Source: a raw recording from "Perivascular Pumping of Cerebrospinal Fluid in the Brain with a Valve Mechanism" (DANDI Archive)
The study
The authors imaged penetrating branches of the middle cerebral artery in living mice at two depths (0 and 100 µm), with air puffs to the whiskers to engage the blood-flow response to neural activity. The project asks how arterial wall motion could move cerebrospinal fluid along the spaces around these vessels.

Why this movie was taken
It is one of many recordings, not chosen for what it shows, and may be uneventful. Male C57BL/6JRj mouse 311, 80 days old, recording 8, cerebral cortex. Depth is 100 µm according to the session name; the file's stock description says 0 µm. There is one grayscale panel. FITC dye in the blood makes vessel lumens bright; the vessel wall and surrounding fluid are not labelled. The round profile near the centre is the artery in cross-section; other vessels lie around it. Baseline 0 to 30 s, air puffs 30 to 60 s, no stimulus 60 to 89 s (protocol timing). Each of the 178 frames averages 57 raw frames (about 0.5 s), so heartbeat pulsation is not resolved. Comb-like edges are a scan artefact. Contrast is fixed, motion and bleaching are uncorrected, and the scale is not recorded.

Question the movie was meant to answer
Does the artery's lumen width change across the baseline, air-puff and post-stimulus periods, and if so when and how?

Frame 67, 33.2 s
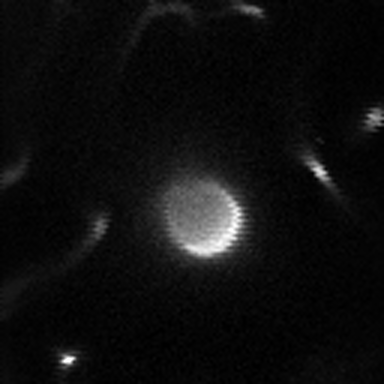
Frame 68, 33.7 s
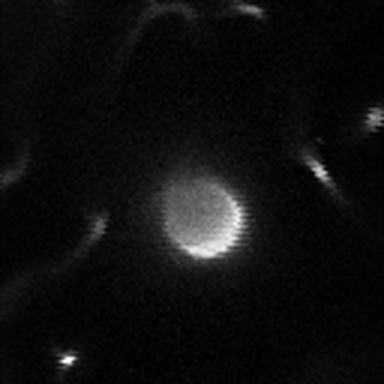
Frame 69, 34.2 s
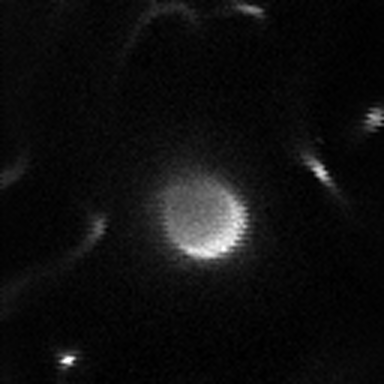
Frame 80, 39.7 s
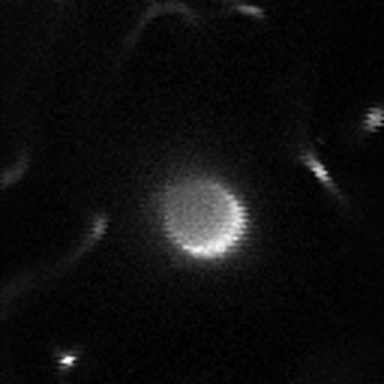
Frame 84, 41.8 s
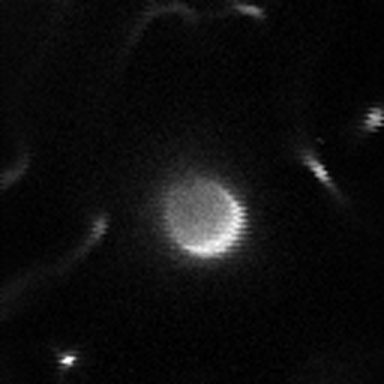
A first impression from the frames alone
A quiet arteriole begins to cycle during stimulation: three relaxations about 12 to 13 s apart, then none. Seen: width holds to about one percent for 32 s, then rises start near 33, 45 and 58 s, with gains of about 10, 2 to 3 and 5 percent of baseline width. The spacing is close to even, and a fourth rise expected near 70 to 71 s is absent. Known: arteriolar muscle can oscillate near 0.1 Hz, and rhythmic drive can entrain it. Inference: the puffs may push a muscle and endothelium network that is stable at rest into a slow oscillation with a reset phase, which stops when drive ends. Ordinary adaptation predicts one decay; simple damped ringing predicts a third rise smaller than the second, which was not seen. The earlier summary says another recording of this mouse has rises at similar times, which would favour phase reset, but says other recordings differ. Three events in one trial could also be separate arousal or movement bouts.

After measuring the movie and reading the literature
Artery re-dilates late in puffing, no clear rhythm
A mouse brain artery widened about 3 s after whisker puffs were due to start, narrowed while they continued, then abruptly re-widened near their scheduled end; all six recordings show a second widening, but at differing times, so the proposed 12 to 13 s rhythm is not supported.

Said first: the cause is untested. Logged puff times, movement, pupil and unstimulated recordings are not available, arousal state is not in the record, and one test I had leaned on, clustering of late rises near puff end, came out non-significant when its window was left free (p 0.14).

What is seen. The artery is quiet to 32.7 s, widens by about 8%, loses 77% of that, then re-widens abruptly by 3.5-3.8% from 58.4 s. The middle relaxation is small, 0.8% from trough to peak or about 1.2% above a fitted decay. No comparable fourth rise occurs. Surround drift is below 0.4 px. Averaging 57 raw frames cannot produce events 12-26 s apart; a slight focus change is not excluded, and percentages in this movie depend on threshold.

Does it cycle? Counted over all movies, 6 of 6 recordings (3 mice) rise first at 32.9-33.7 s and 6 of 6 show a later rise of at least 3%; 5 of 6 had lost at least half the dilation first. But only 2 of 6, both of one vessel in mouse 311, show the 33, 45, 59 s pattern (r2: 33.2, 44.8, 58.9 s). Mouse 314 r8 rises at 59.4 s without a middle event. Others rise at 49.8 s (311 r3, upper depth), 41.3 and 61.4 s (314 r5), 49.6 and 75.3 s (307). Gaps run from 8 to 26 s. A general oscillation with a fixed period is not supported.

Evidence on the other side must be stated. The two recordings of this vessel agree even with the last event removed (r 0.59, p 0.012) and over 40-56 s alone (r 0.73, p 0.037), and both peak at 0.085 Hz during the puff window, far above baseline. Even spacing as in this movie arises by chance in 2.5-12% of random draws. So in this one vessel, repeatable timing is likely; a vascular phase reset, repeated stimulus irregularities, or a repeated neural or behavioural response would all give it.

My reading (inference, about 55%) is separate dilations driven by discrete neural, arousal or movement inputs with slow recovery. Mice given 30 s whisker puffs run at onset and offset, and their arterioles show early and late dilation (PMC9780254), the nearest work I opened. Its late component is a rival (about 15%). Onset about 3 s after nominal start makes the puff clock uncertain, and three of the four rises near 60 s precede the nominal end.

The source paper (PMC10509587) and two relatives could not be opened, so prior plotting there is unknown. What remains new is modest: the fall and abrupt re-dilation of single trials in these six recordings, which an average would smooth. The oscillator idea stands at about 8-10%.

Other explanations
1. Late, astrocyte-linked component of sustained hyperaemia (PMC9780254), about 15%. For: smooth-muscle calcium falls again at 20-30 s there; rises here come 25-26 s after onset in 3 of 6 recordings. Against: abrupt, and absent near 59 s in 2 of 6. Untested (no calcium).

2. Puff-started, phase-reset vascular oscillator, about 10%. For: 311 r2 and r8 share three times; in-puff spectral peak 0.085 Hz in both (1.0% in r8, 2.5% in r2) against about 0.2% at 0.078 Hz in baseline; random timing gives intervals as even as r8's in 2.5% of draws (12% if the second event is put at 44.8 s). Against: peak frequency in the other four is 0.055-0.11 Hz; with only 2-3 events in a 29 s window a spectral peak is weak evidence; 311 r3 does not align with r8 (r -0.10; upper depth); 314 r8 aligns only through the 59 s event (r 0.70 falls to 0.22, p 0.20, without it).

3. Uneven puff delivery, about 12%. For: explains exact repeats in the same vessel and a shared 59 s rise. Against: no log; 2 of 6 lack it.

4. Spontaneous events, about 6%. For: 314 r5 has a 2.9% baseline rise at 24.1 s, 307 drifts before puffs, 314 r8 has sub-2% bumps. Against: main baseline is quiet.

5. Focus or threshold artefact, about 2%, least excluded for the middle bump.

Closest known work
PMC9780254 (opened in part), nearest: awake mice, penetrating arterioles, 30 s whisker air puffs, early and late dilation, running at onset and offset. Differs: the average shows progressive late widening; here single trials lose much of the dilation and re-dilate abruptly. What is left as new is only this single-trial shape, seen in 6 recordings from 3 mice.

PMC13138759 (opened in part): model where about 0.1 Hz vasomotion arises at rest and is disrupted by active drive, the opposite of the proposal.

PMC11023696 (opened in part): vasomotion locked to 0.25 Hz visual stimuli with training; rhythm imposed by the stimulus.

PMC12567072 (opened in part): CSF valve model, used to identify the source citation; no such traces in the passages read.

PMC7441569 (abstract only): dilation-driven fluid exchange; repeated rises not mentioned.

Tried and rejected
Per-angle half-of-rim threshold failed in the main movie. Thresholds of 0.5 and above are noisy or lose the signal there. Motion proxies: no burst at rises in main; 311 r2 shows small sharpness changes near 42 s and 311 r3 a frame-difference spike near 50 s, not enough to assign cause. Clustering near 60 s: nominal p 0.004 withdrawn, p 0.14 with a free window. Pairwise alignment is weak evidence: 311 r3 and 307 r2, different mice, reach r 0.72 at the test's floor p of 0.011, uncorrected for 15 pairs.

